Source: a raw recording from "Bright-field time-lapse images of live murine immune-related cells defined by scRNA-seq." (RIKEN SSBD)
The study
Single live mouse cells were filmed in bright field, then isolated by an automated cell picker and profiled by single-cell RNA sequencing, which gave each cell its type. One set covers three cell lines (T cell, leukemia, hematopoietic progenitor); the other covers primary peripheral blood mononuclear cells (CD4+ T, CD8+ T and B cells).

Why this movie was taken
It is one of many single-cell recordings in a collection linking live images to sequencing-defined cell type, and was not chosen for any event. It follows one primary blood B cell. No treatment, stimulus or control is recorded; medium, temperature and substrate are unknown. Imaging: Nikon Ti2-E inverted microscope, 20x objective, one focal plane, no fluorescent marker; grey level is optical contrast and depends on focus. There are 30 frames, 1 min apart, 0 to 29 min, in a single panel. The 32 x 32 µm crop (0.08 µm per pixel as shown, enlarged 4x from 0.32 µm pixels) appears to be re-centred on the cell in each frame (inferred), so travel across the dish cannot be read. Contrast is fixed; no frames were dropped or averaged.

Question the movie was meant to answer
What do the cell's outline, size and internal texture look like over 29 min, and do they change or stay the same?

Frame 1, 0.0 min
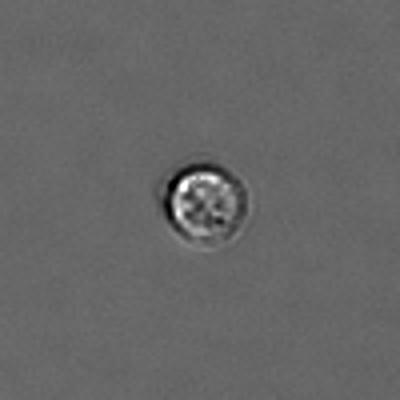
The cell is a primary mouse blood B cell, assigned that type by its own transcriptome after filming. Resting B cells are small lymphocytes: a nucleus packed with clumped heterochromatin nearly fills them, leaving a thin shell of cytoplasm with few mitochondria and vesicles. Beneath the membrane, cortical actin tied to it by ERM proteins keeps the cell round and under tension. In the body these cells circulate until chemokines, integrin ligands or antigen make them polarise, crawl or spread, and activation enlarges them over many hours. No stimulus is recorded here, so the film asks whether an isolated B cell holds its outline, size and texture over 29 min.

At the start the cell is compact and nearly round, about 7 µm across, as expected for a small, unactivated lymphocyte. Its margin is smooth, with no lamellipodium, uropod or large bleb, so the cortex is probably contracting evenly and the cell is unpolarised and weakly attached, if at all. Dark and bright patches mottle the interior; they probably combine chromatin clumps with overlying organelles, which unlabelled contrast in one focal plane cannot separate. The intact edge and structured interior suggest a living cell, though one frame cannot prove it. The rim's uneven darkness may be partly optical, so it does not establish a front and rear.

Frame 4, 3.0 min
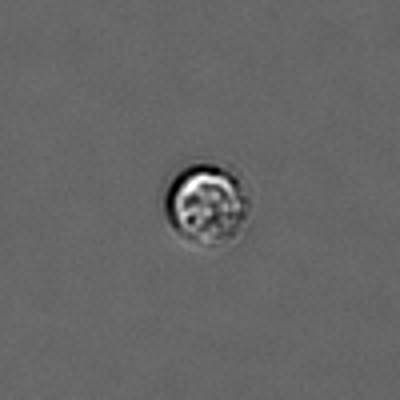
The B cell keeps its projected size of about 7 µm and stays compact, but its surface is not static: one side of the cortex has become irregular. The margin there turns bumpy by 2 min and is broken into small lumps at 3 min, while the opposite side remains a smooth arc. Local actin remodelling could do this, as small ruffles, clustered microvilli or minor blebs where the membrane lifts off the cortex; bright field at this resolution cannot tell them apart. Without elongation or a uropod, this is not yet polarisation for crawling.

The interior patches rearrange from minute to minute, so few can be followed. Condensed chromatin in a resting nucleus would not be expected to reorganise so fast. More likely the whole cell or its nucleus is turning, or organelles are moving through the thin cytoplasm, with focus drift contributing. Rolling of a loosely attached cell could also bring a rougher patch of surface into profile.

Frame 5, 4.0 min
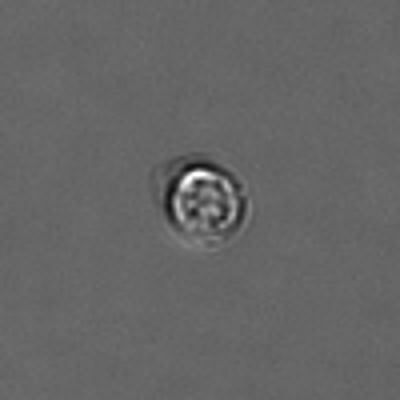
The B cell is probably pushing out a thin fold or shallow bleb from the side that was smooth a minute ago. A faint, curved fringe now stands about 1 µm beyond that margin, where the cell edge has also lost some of its sharp contrast. Such weak contrast fits a thin sheet or organelle-free cytoplasm. Arp2/3-driven actin growth could extend a ruffle within a minute, and pressure could inflate a bleb as fast where membrane detaches from the cortex. A change of focus could add a halo, but would not easily explain such a one-sided fringe.

The lumpy side has meanwhile mostly rounded up into a continuous arc with one small notch, so its roughness was short-lived. Surface activity has either moved around the cell or been carried there by rolling. The main body stays compact, and the interior mottling has rearranged again. One frame of protrusion does not establish a front, so polarisation remains unproven.

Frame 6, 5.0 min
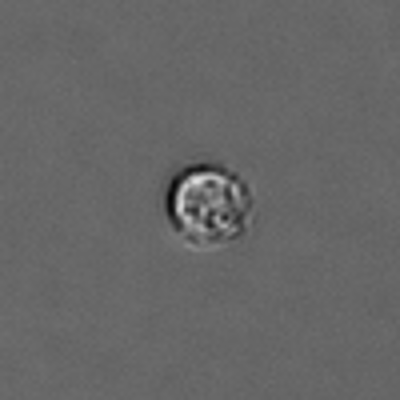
The B cell has lost its faint fringe within a minute, and surface activity is back on the opposite side. Where the fringe stood there is again a smooth, sharp arc, so the fold or bleb was probably pulled back: a ruffle by actin disassembly and membrane tension, or a bleb by a new actomyosin cortex. It could also have turned out of profile. Such a short life argues against a stable leading edge.

The opposite margin, nearly rounded at 4 min, is broken into lumps again, with a low-contrast bulge beyond a bright internal band. Its return to the side that was rough at 3 min weakens my suggestion that activity had simply moved around the cell; this cortex may be repeatedly remodelling, though rolling remains possible.

The body stays about 7 µm across and unelongated. A dark spot ringed by brightness now shows near the lumpy side, perhaps a vesicle or granule brought into focus.

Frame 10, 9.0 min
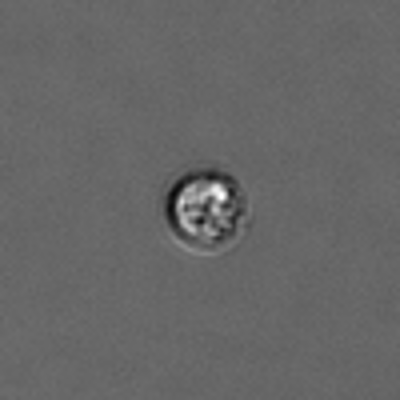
The B cell makes its clearest protrusion so far and then loses it, so its cortex produces short-lived bursts of shape change without a lasting front. At 6 min a knob extends about 1.4 µm from the side that was lumpy, and the body tapers slightly toward it. This could be a bleb, where pressure pushes out membrane freed from the cortex, or a stubby actin-driven projection. By 7 min the knob is gone and the cell is round again. A recovering actomyosin cortex probably drew it in, though turning could have hidden it; no shed fragment is visible nearby.

That side stays smooth at 7 min and is only slightly angular at 8 min, while small bumps appear elsewhere on the margin at 7 min. By 9 min the first side is notched again, favouring recurrent local remodelling, with rolling still possible.

Overall size is unchanged. The interior keeps rearranging: a dark spot sits in nearly the same place at 8 and 9 min, but the pattern around it is almost wholly replaced, so it need not be the same structure and a turn between them cannot be excluded.

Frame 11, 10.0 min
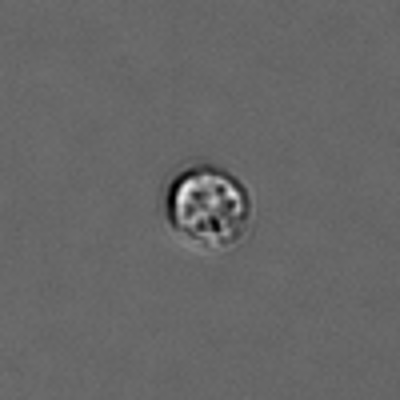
The B cell's rough stretch now seems to occupy a neighbouring part of the margin, while the cell keeps its size of about 7 µm. The side that was notched at 9 min has largely smoothed into a continuous arc. The adjacent dark border, continuous a minute ago, is now cut in and lumpy. A pale rim beyond it completes the round outline, but a rim like this has lined the same side since the start and reaches no farther now. It is probably cell edge, perhaps organelle-poor cytoplasm, made pale by one-sided light rather than a new bleb. The change therefore lies just inside the cell's edge, where cortex, organelles or nucleus have shifted.

This change of place weakens my case for one repeatedly active site. The cell may have turned and carried its rough patch along, or cortical actomyosin may have relaxed in one place and remodelled in the next. The interior now shows several separate dark spots, the darkest beside the rough margin. They could be chromatin clumps or organelles, but none can be matched securely to 9 min, so turning remains unproven. No lasting front has formed.

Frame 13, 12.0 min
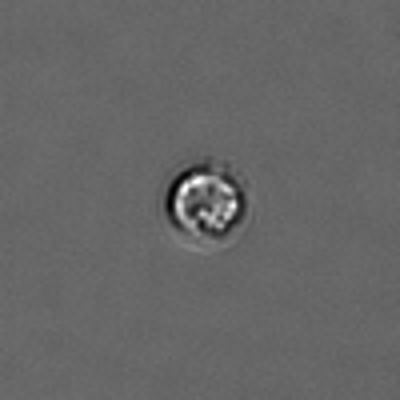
The B cell begins a small projection on one side while material just inside its edge shifts on the other. On a margin that was smooth at 11 min, two stubs under 1 µm long stand beside a pale gap at 12 min. They may be tiny projections or the flanks of a small bleb.

On the opposite side the inner dark border changes each minute: it partly re-forms at 11 min, then carries a deep notch beside an angular corner at 12 min. The pale rim about 1 µm outside it stays where it has been since the start, so the outer membrane there has probably not moved. A shift of the dense body of the cell, perhaps the nucleus with its attached organelles, within a stationary outline would fit; so would remodelling of the cortex, with tilt or focus adding to the change.

Simultaneous changes on both sides weaken the idea of one rough patch carried around by rolling. The interior rearranges again, but the cell neither enlarges nor elongates, so there is still no crawling polarity.

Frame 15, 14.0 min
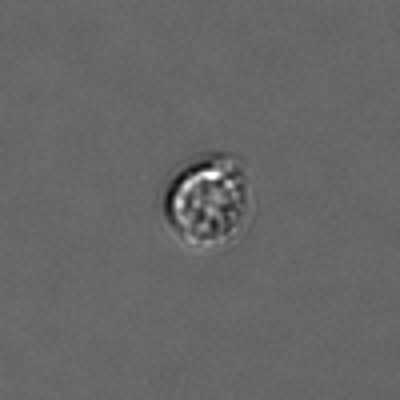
The B cell keeps and enlarges the projection it had just begun, the first one seen to last more than a minute. The two stubs seen at 12 min now look like the flanks of one small bleb: a pale bump stands between them at 13 min, and a faint dark arc caps a broader dome at 14 min, about 1 µm beyond the usual outline. Growth and broadening over two minutes would fit a bleb that is being refilled or lined by new cortex, but slow actin-driven protrusion is equally possible.

On the opposite side the deep notch has closed by 13 min, leaving a nearly round body inside the narrow pale rim that has always marked that side. By 14 min granular material reaches almost to this rim, which itself lies little farther out than before. Organelles may have moved into cytoplasm that held few of them, but the sharp dark border has also faded along about half the cell, so tilt, thinning or a focus change could produce the same look. The cell is slightly longer, near 8 µm, mostly because of the dome; with only this small projection it has no established front, and no real growth in volume need have occurred.

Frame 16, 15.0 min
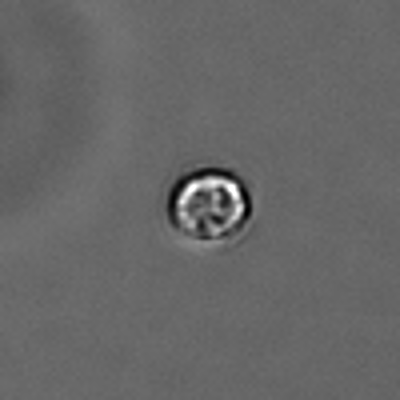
The B cell loses its dome within a minute and becomes compact again, with a sharp border around most of its edge. The granular margin opposite has also drawn in by roughly half a micrometre and is flattened. A cortex regaining actomyosin tension could pull in a bleb or fold and make the cell thicker and steeper-edged. The strongly bordered body now measures about 6.7 by 6 µm, but the pale rim still extends beyond its flattened side, and the whole projected area is only about 5% smaller than a minute earlier. The cell has therefore rounded rather than shrunk.

The fine granules give way to a few coarse dark patches converging near the centre, perhaps chromatin clumps or nuclear folds. Such a broad change in rim and texture also fits a focus shift or tilt, and a large, out-of-focus body passes beside the cell in this frame alone, so disturbed fluid may have helped. Some of the spreading I inferred at 14 min may thus have been optical. Quick recovery of a round outline argues against stable spreading or polarisation.

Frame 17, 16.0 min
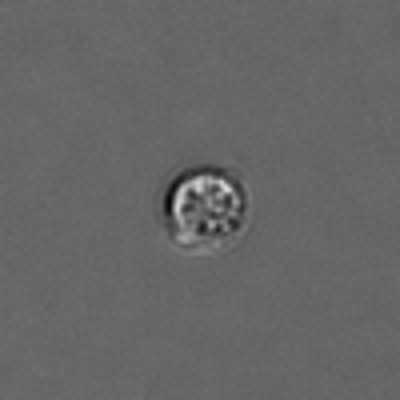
The B cell keeps its overall size as the inner border opens on the side that was flattened a minute ago. That side's outer edge moves out by about 0.4 µm, back to its usual place, restoring a nearly round outline about 7 µm across; the projected area does not change measurably. This is recovery of the ordinary shape rather than a new bulge. One corner does carry a new bright patch just outside the row of dark spots. It could be a small bleb or ruffle, or organelles lying in thin cytoplasm, and one frame cannot separate these. The opposite margin stays a smooth arc.

The coarse central patches have given way to many separate dark spots, several arranged around the periphery of the body. Heterochromatin clumps at the nuclear edge would look like this, as would mitochondria around the nucleus. The border has also softened elsewhere, so a tilt or focus shift probably contributes to the new texture. There is still no elongation.

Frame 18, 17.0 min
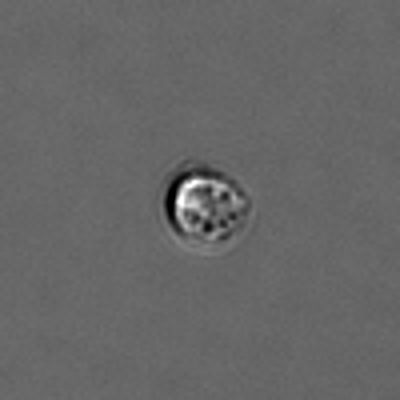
The B cell loses its bright corner patch and raises a small peak about a quarter of the way around its edge, so surface activity again shifts within a minute. The dark border has closed over the place where the patch stood, leaving only the smooth pale rim usual on that side. A small bleb or ruffle drawn in by a recovering actomyosin cortex would do this. The new peak, on a margin that was rounded at 16 min, rises about half a micrometre and holds a pale patch. It could be a small bleb or an actin-driven point; the rest of the body is compact and not elongated, so it is not a front. A faint fringe also stands off the strongly bordered side, weaker than the one at 4 min.

A row of dark spots again lies beside the pale rim, but the interior as a whole matches the previous minute no better than unrelated patterns would. The row may be a new arrangement of chromatin clumps or organelles, so it cannot rule out a turn of the cell or nucleus.

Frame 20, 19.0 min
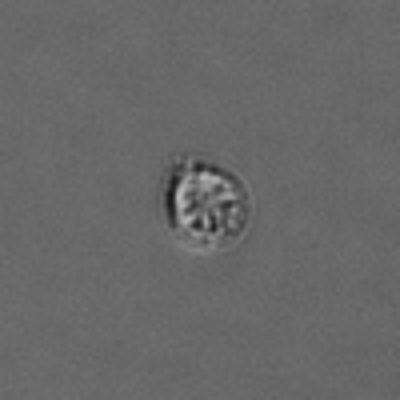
The B cell pulls in its peak, then opens the opposite kind of site: tiny projections rise where the border had been strongest. By 18 min the peak is gone and most of the body is a compact, sharply bordered arc. The side with the pale rim is ragged, with bright patches just outside the dark border, perhaps small blebs or ruffles at one corner. By 19 min these patches are gone. Granular material lies behind a smooth edge there, but that edge is close to its usual position, so a fresh bulge is not established.

Across the cell, a margin that was smooth at 18 min now has a pale gap flanked by tiny stubs, like those at 12 min, perhaps another small bleb. They stand at a different part of the margin, so this cell does not protrude from one site only. Pressure inside a contractile cell could open weak points, though separate actin bursts would also fit.

The spots have given way to short dark streaks. The dark border is weaker than at any earlier time, which suggests flattening, tilt or a focus shift and may account for the granular look. The cell is about 7 µm across, with no single front.

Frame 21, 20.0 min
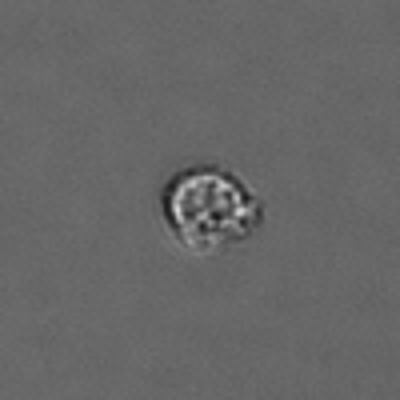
The B cell probably tightens its cortex where the tiny stubs stood while a new knob bursts out elsewhere. The gap flanked by stubs has closed into a continuous, sharp arc, as expected if actomyosin was rebuilt there. A lobe now carries a knob about 1 µm long, with a bright patch at its base and a dark cap, on a side that had no knob a minute ago. Pressure driving cytoplasm through a weakened cortex could inflate such a bleb, although a local actin burst could also make it. Between this lobe and the pale side the margin is indented, which makes the pale, granular margin look like a second lobe; its outer edge has not advanced, so only the knob is clearly a protrusion.

The knob stretches the profile to about 8 µm, but the main body remains near 7 µm, so this is local protrusion rather than growth. The streaks have given way to separate dark spots, some near the lobe, perhaps displaced organelles or a refocused nucleus. The knob is a brief asymmetry that would need to persist to count as polarity.

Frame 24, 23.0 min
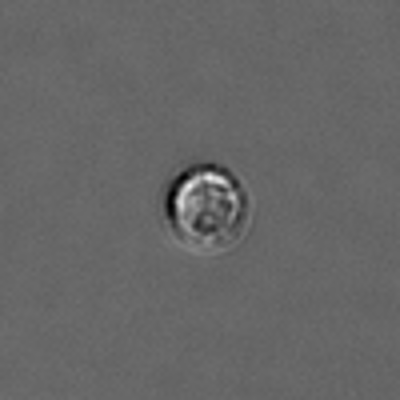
The B cell takes back its knob and returns to a smooth, nearly round shape, so the asymmetry at 20 min did not become polarity. The fast step comes first: by 21 min the knob has shrunk to a slight corner with a bright patch at its base, and the indentation beside it has closed. A rebuilt actomyosin cortex probably pulled the membrane in, with no shed fragment visible nearby. The corner is gone by 22 min, when small bright patches sit outside the border on the pale side; by 23 min a smooth pale rim encloses that side.

That rim is the same one seen since the start, in the same direction while the interior and the protrusions change. It is therefore better read as the cell's ordinary edge under one-sided light than as a bleb or fold. The small patches at 22 min are brief and could be minor ruffles or organelles near the edge.

The separate dark spots give way to a softer interior with one dark ring, perhaps a nuclear fold or clustered organelles, though focus could contribute. The cell remains about 7 µm across.

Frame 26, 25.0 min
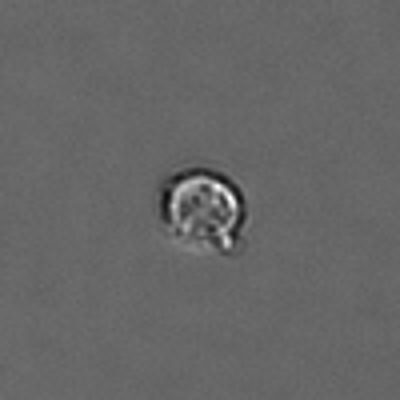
The B cell stays nearly round for another minute, then pushes out a new knob, so its cortex can still make sudden local protrusions after a quiet spell. At 24 min the only surface change is a faint, shallow bump on the strongly bordered side. By 25 min it is gone, and a stubby knob with a bright core and dark cap projects about 1 µm from one end of the pale side, a different place from the knobs at 6 and 20 min. Cytoplasm driven through a weak spot in the cortex could inflate such a bleb within a minute; a local actin burst remains possible. The scattered sites argue against one permanently weak patch, unless the cell has turned between them. The dark border has opened beside the knob, leaving a ragged pale zone, but its outer edge has not moved out, so it need not be a protrusion.

The dark ring has given way to separate spots, perhaps chromatin clumps or organelles, with turning or focus contributing. The body remains about 6.5 to 7 µm across, and one new knob does not establish a front.

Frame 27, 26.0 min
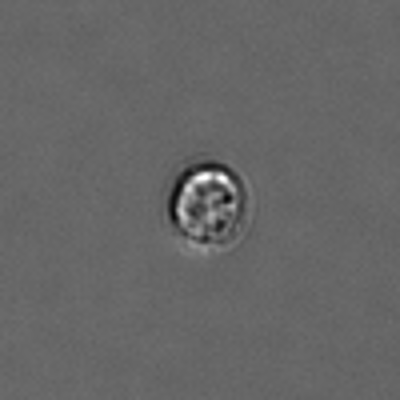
The B cell takes back its new knob within a minute and closes its margin, so this protrusion was as brief as those at 6 and 20 min. The bright core and dark cap are gone with no shed fragment nearby, and a thin, beaded dark line now closes the ragged gap beside it. A rebuilt actomyosin cortex probably pulled the membrane in, though turning could have hidden the knob.

A faint, curved fringe now runs just under 1 µm outside the margin where the knob stood, joining a small pale tuft. It could be a shallow bleb or thin fold left as the knob flattened and spread. However, a weaker ring also follows the opposite border, so part of it is probably halo.

The interior spots have become fewer and coarser, the darkest near the edge, perhaps chromatin clumps or organelles seen after a turn or focus shift. The compact body, about 6 to 6.5 µm across, shows no growth or lasting front.

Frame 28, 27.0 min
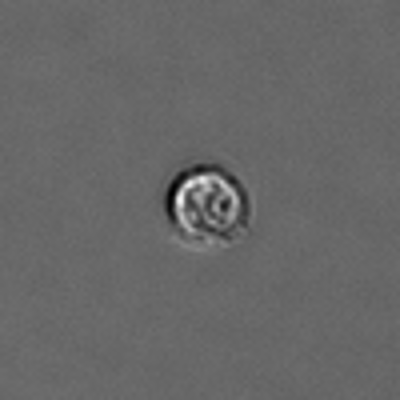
The B cell holds its outline while the border just inside its pale side opens again, so the sealed edge at 26 min was brief. The beaded dark line has broken into oblique streaks, and the small pale tuft has given way to a ragged zone reaching about 1 µm beyond them, with a smooth, faint outer edge. That outer edge lies where this side's rim has usually been and slightly inside its position a minute ago, so membrane has not pushed out here. The streaks may be cortex, organelles or a nuclear border rearranged within the cell; a shallow fold lying over them is possible but not required, and tilt or focus could contribute.

The coarse spots give way to curved dark bands, one looping around a dark spot near the edge. These could be nuclear folds, chromatin or organelles seen after a turn; the more continuous bright ring inside the border suggests that focus also shifted. The cell remains rounded at about 7 µm including the pale zone, without growth or elongation.

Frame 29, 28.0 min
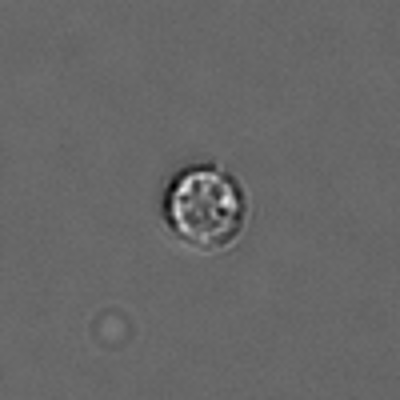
The B cell smooths its pale side into a continuous, rounded margin within a minute, while its cortex opens slightly on the opposite side. The oblique dark streaks are gone, and grey cytoplasm with one pale patch now reaches almost to a thin, even rim whose outer edge has not moved. Cytoplasm or organelles may have redistributed beneath a stationary membrane, though a focus shift could also smooth this edge. Opposite, a pale bump well under 1 µm interrupts the strong dark border, probably a tiny bleb or actin-driven projection.

The curved bands give way to separate dark spots around the periphery, as chromatin clumps at the nuclear edge or organelles would look. The darkest lies about half a micrometre from the darkest spot at 27 min, but the two interiors are otherwise no more alike than unrelated frames, so this may be coincidence and does not exclude a turn. The cell stays at about 6.5 to 7 µm, unpolarised. A blurred, separate body about 12 µm away is probably drifting material, with no evidence that this cell shed it.

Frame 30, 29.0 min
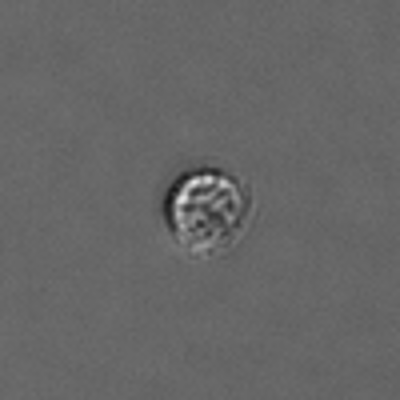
The B cell ends the film with its outline still round and its edge still changing in small ways. The tiny bump seen a minute ago is gone and a continuous dark border replaces it, as rebuilt actomyosin would do. A thin dark fringe now stands about half a micrometre off a neighbouring margin, perhaps a shallow fold or bleb. On the pale side the even rim has broken up, and small dark spots and a pale bar lie almost at the edge. The outer edge there has not advanced, so organelles may simply lie closer to the membrane; a tilt or focus shift could also soften this border. The peripheral spots have given way to streaks elsewhere, and none can be matched securely.

Over 29 min, then, the cell stays near 7 µm and unpolarised, while small protrusions come and go and the texture changes minute by minute. That fits a living, unspread lymphocyte with a restless cortex, but does not prove B-cell identity or activation. The blurred body has disappeared from view, supporting drifting material.

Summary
A small B lymphocyte keeps its shape through a balance: contractile cortical actomyosin, tied to the membrane, holds the cell round against internal pressure. Where that layer weakens, cytoplasm can inflate a bleb; where actin polymerises, a ruffle can grow. This cell probably does one or both from time to time while its body stays near 7 µm and unpolarised. It begins smooth and round at 0 min, roughens on one side by 3 min and shows a faint fringe elsewhere at 4 min. Knobs of about 1 to 1.4 µm appear at 6, 20 and 25 min, and each is gone or nearly gone a minute later. A slower projection starts as two stubs at 12 min, grows to a dome by 14 min and is lost by 15 min, when the cell is at its most compact. Small peaks or stubs follow at 17, 19 and 28 min. These sites are scattered around the margin. One side is drawn pale in every frame, and its repeated changes lie mostly inside a nearly stationary outer edge. The interior mottling is replaced nearly every minute. The molecules are inferred; none is labelled.

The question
The movie answers partly. Size is the clearest part: the projected area varies by only about 3% around its mean, with a body near 7 µm throughout and protrusions lengthening the profile to about 8 µm at 14 and 20 min. At 15 min the cell rounds up without a real loss of area. Volume cannot be measured from one plane. The outline changes briefly and reversibly, from smooth (0, 23 min) to knobbed (6, 20, 25 min), without lasting elongation. Texture changes most: the pattern in one frame resembles the next no more than it resembles a frame 11 min away. The film cannot say whether chromatin, organelles, rotation or focus causes this. It cannot establish what is typical of B cells: of three other B cells in the collection, two stayed almost smooth and round and a third, larger one protruded more often than this cell.

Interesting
First, the knobs rise and disappear within about a minute each. In other cells a bleb expands in roughly 10 to 30 s and retracts over 1 to 2 min as a new cortex forms beneath it (PMC4632591), so pressure-driven blebbing with rapid cortical repair fits, including the slower dome at 12 to 14 min. I am fairly sure the knobs are real, but unsure of the mechanism, since actin-driven projections can be as quick. Faster imaging with membrane and F-actin reporters, plus myosin inhibition, would test it: an actin-free membrane at first would indicate a bleb.

Second, the clear protrusions do not come from one side. The knobs at 6, 20 and 25 min and the dome at 14 min lie at different parts of the margin, so either weak points arise at many places in the cortex or the cell turns between bursts. The side that looks pale is probably optical: its direction stays fixed for 29 min, and a T cell on the same plate shows a fixed asymmetry along nearly the same axis. I am fairly confident of this, but a lasting cell polarity is not strictly excluded. Rotating the dish, or labelling ERM proteins and surface landmarks, would separate the causes.

Third, the interior pattern changes faster than a resting nucleus should reorganise. The cell or nucleus may tumble, but rotating one frame within the image plane does not recover the next, so turning in that plane alone is not supported; tumbling out of the plane, moving organelles and focus changes all remain. The same fast loss occurs in other cells of the collection, so it is not special to this one. Rapid three-dimensional imaging of DNA and mitochondrial labels would show which it is.

